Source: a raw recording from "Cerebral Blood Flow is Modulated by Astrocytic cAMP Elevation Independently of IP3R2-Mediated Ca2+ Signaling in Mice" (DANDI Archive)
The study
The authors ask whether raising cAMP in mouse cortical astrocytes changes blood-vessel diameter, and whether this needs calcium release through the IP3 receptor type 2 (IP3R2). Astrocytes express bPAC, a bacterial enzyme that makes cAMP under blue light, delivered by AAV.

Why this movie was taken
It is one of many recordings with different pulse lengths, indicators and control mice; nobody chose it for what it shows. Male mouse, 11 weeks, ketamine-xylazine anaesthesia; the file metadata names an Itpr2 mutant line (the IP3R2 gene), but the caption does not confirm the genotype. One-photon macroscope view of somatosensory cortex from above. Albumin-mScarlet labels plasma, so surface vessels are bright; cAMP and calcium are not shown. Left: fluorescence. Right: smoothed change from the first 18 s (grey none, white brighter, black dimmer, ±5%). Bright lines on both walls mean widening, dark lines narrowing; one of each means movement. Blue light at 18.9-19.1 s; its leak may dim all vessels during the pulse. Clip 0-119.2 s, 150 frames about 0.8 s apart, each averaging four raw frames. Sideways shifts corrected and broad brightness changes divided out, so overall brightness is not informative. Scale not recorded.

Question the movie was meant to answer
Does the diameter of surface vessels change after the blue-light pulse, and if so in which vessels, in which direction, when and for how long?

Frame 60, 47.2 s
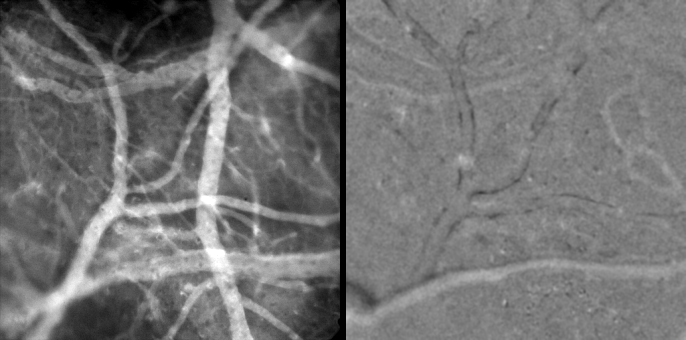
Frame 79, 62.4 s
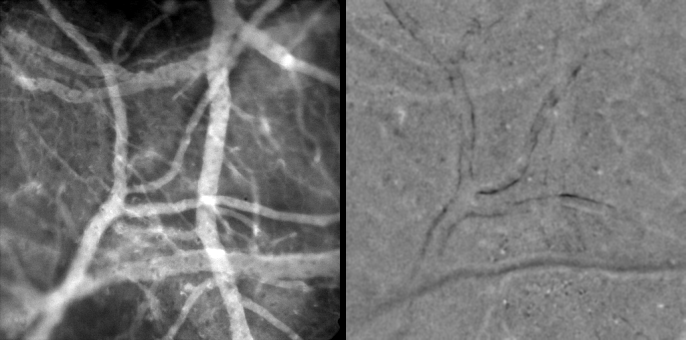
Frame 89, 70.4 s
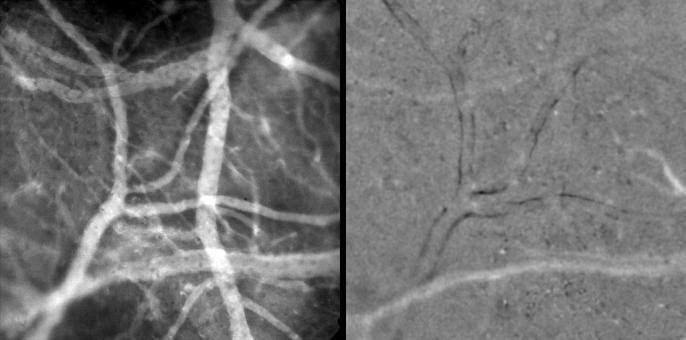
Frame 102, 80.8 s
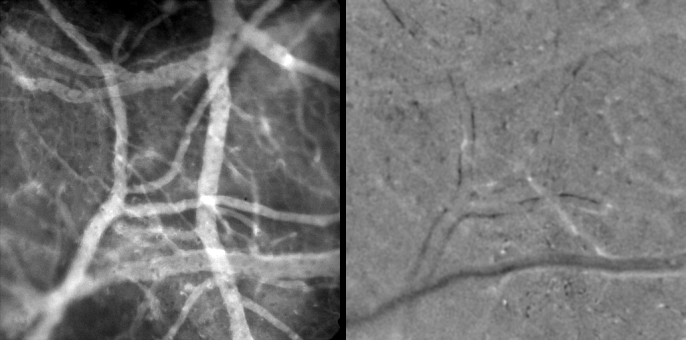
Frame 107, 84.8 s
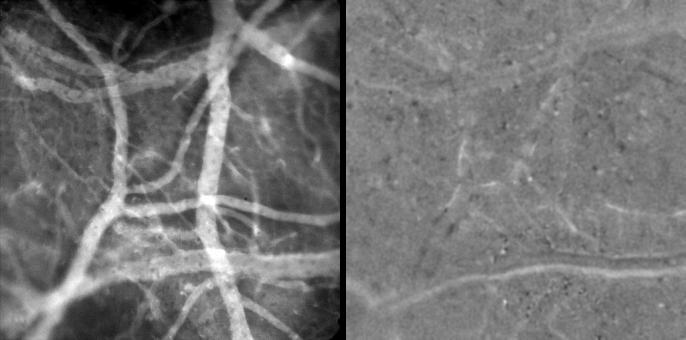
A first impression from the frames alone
Late, sustained arterial constriction long after a 0.2 s bPAC pulse. Seen: from about 41 s dark lines build on both walls of connected arteries. They deepen to about 3-5% narrowing at 73-80 s, without a return to baseline in the left artery. The swings before the pulse were only 1-2%. The large trunk changes by less than 1%, and branches of different orientation narrow together, so a sideways shift explains it poorly. Inference: the delay is too long for a signal that simply follows a brief cAMP rise, so any link would need a slow intermediate (metabolic, a constrictor lipid, or a change in smooth-muscle set point). Slow spontaneous drift in tone remains possible, because the 18 s baseline is shorter than this event.

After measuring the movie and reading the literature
Slow artery narrowing, perhaps ordinary drift in tone
Seven of seven measured segments of a connected set of brain-surface arteries narrowed by about 2-4% for some 40 seconds after a brief light pulse, but most were already shrinking before the pulse and their resting width differs as much between two recordings, so the pulse cannot be shown to be the cause.

Tests that the causal claim needs come first. No no-light run, longer baseline or control with clearly reactive arteries is available, so a link to the pulse cannot be tested properly here. A rough circular-shift test gives p = 0.026 for the three 200 ms bPAC movies but 0.071 for all four, and 0.25 and 0.29 for the two 200 ms movies that were not chosen for this feature.

What is seen: in this movie 7 of 7 segments of the left arterial network narrowed, by 2.9% on average at 41-81 s and 3.8% at 73-80 s. Both walls moved inward in all seven, while the neighbouring large trunk changed by 0.1% or less at 41-81 s. Blur, brightness, background tilt, motion, repeated background division and coarser sampling do not produce it. The excerpt is the weak point: 18 s of baseline may have caught a wide phase.

Two parts of the first description fail. Six of seven segments were already shrinking before the pulse; against the last seconds before light the mean change is only 2.0%. And six of seven returned to baseline at 82-87 s, in an abrupt reopening; only the segment below the branch point stayed narrow.

The most telling comparison is movie 174, the same vessels in another recording. Its pre-light baseline is narrower in 7 of 7 segments, by 3.7% on average, as large as this event; its pre-pulse swing is 4.1%. Either resting tone wanders that much, or earlier pulses leave lasting narrowing; recording order is not known.

Other movies are mixed. Late narrowing appears in 2 of 3 other bPAC plasma movies: 6 of 6 arterial segments in 170 and 4 of 4 in 145, each after a dilation. It is absent at 41-81 s in 174 (0 of 7), despite a longer pulse. The single control is flat, but its vessels may be veins. In a different mouse indicator cAMP stays raised until about 55 s, so the delay does not by itself demand a slow intermediate. Two vessels outside the network also drift narrower without explanation.

The source paper could not be read beyond its title and record. The nearest paper opened, PMC10487464, uses spontaneous diameter changes to recognise arterioles in a similar preparation. I judge spontaneous tone drift most likely (55%), post-response constriction next (35%); neither cause is shown, and the proposed chemical intermediate is untested.

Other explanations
1) Constriction following a bPAC-driven dilation, about 35%. For: dilation then narrowing in 170 (+3.0% at 29 s, then -6.6% at 65 s) and 145 (+2.7% at 34 s, then -4.4% at 87 s); 174 dilates (+4.7% at 54 s) and later falls to -1.7%; in a different mouse the cAMP indicator peaks near 26 s and returns to baseline by about 55 s. Against: in the main movie the network mean shows no dilation above baseline after the pulse until 83 s; the 3 s pulse shows no narrowing at 41-81 s in 0 of 7 segments; trough times scatter from 65 to 99 s; shift test weak without the main movie.
2) Direct blue-light effect, about 5%: reported sign is dilation (PMC5290324). Not excluded by the control, whose vessels may be veins.
3) Focus, motion, brightness or processing artefact, under 5%.
4) The reader's constrictor lipid or metabolic intermediate: untested by any file here. The argument that the delay is too long for a direct cAMP effect is weakened, since indicator cAMP is still raised at 41-45 s.

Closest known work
Nearest opened: PMC10487464. Same: albumin-mScarlet, macroscope, thinned skull, blue LED, spontaneous arteriole diameter changes over 10 min used to recognise arterioles. Differs: awake, Optoα1AR (Gq) instead of bPAC, no significant effect of repeated stimulation on mean diameter. Left as new: only the possible delayed narrowing after a short bPAC pulse under anaesthesia, unproven.
PMC5290324 (opened): blue light dilates arterioles under ketamine-xylazine without an opsin; opposite direction.
PMC4468581 (opened): ChR2 in astrocytes, fast transient flow increase; no late narrowing in the passages read.
PMC12017770 (abstract only): pyramidal-cell firing constricts arterioles through prostaglandin E2. PMC7566700 (abstract only): sustained constriction after seizures. Both have a different trigger.

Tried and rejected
Cannot be run: no-light comparison, longer baseline, recording order, unprocessed raw frames.
Artefacts rejected: frame shifts at most 0.04 px; blur of 1 px under 0.8%, dimming, brightening and clipping 0.02% or less, tilted background 0.3% or less, synthetic -4% recovered as -3.8 to -4.0%. Processing: repeating the broad-brightness division at two scales gave -3.8 and -3.9%, and 2-fold coarser sampling -3.6%, against -3.8% as decoded. Averaging four frames cannot make a 40 s change (inference). The excerpt could mislead: the 18 s baseline may have caught a wide phase.
Not clean: the upper curved branch lost 4-5% in edge width and amplitude at 73-80 s; the simulated blur does not suggest this explains its -3.6%.
Control sensitivity: a synthetic 3% narrowing was recovered in 3 of 3 vessels, but these may be veins. Failed fits in 170, 145 and 148 were not used. Sliding windows within a movie are not an independent null. The circular shift wraps the ends and keeps few independent values, so its p values are rough.

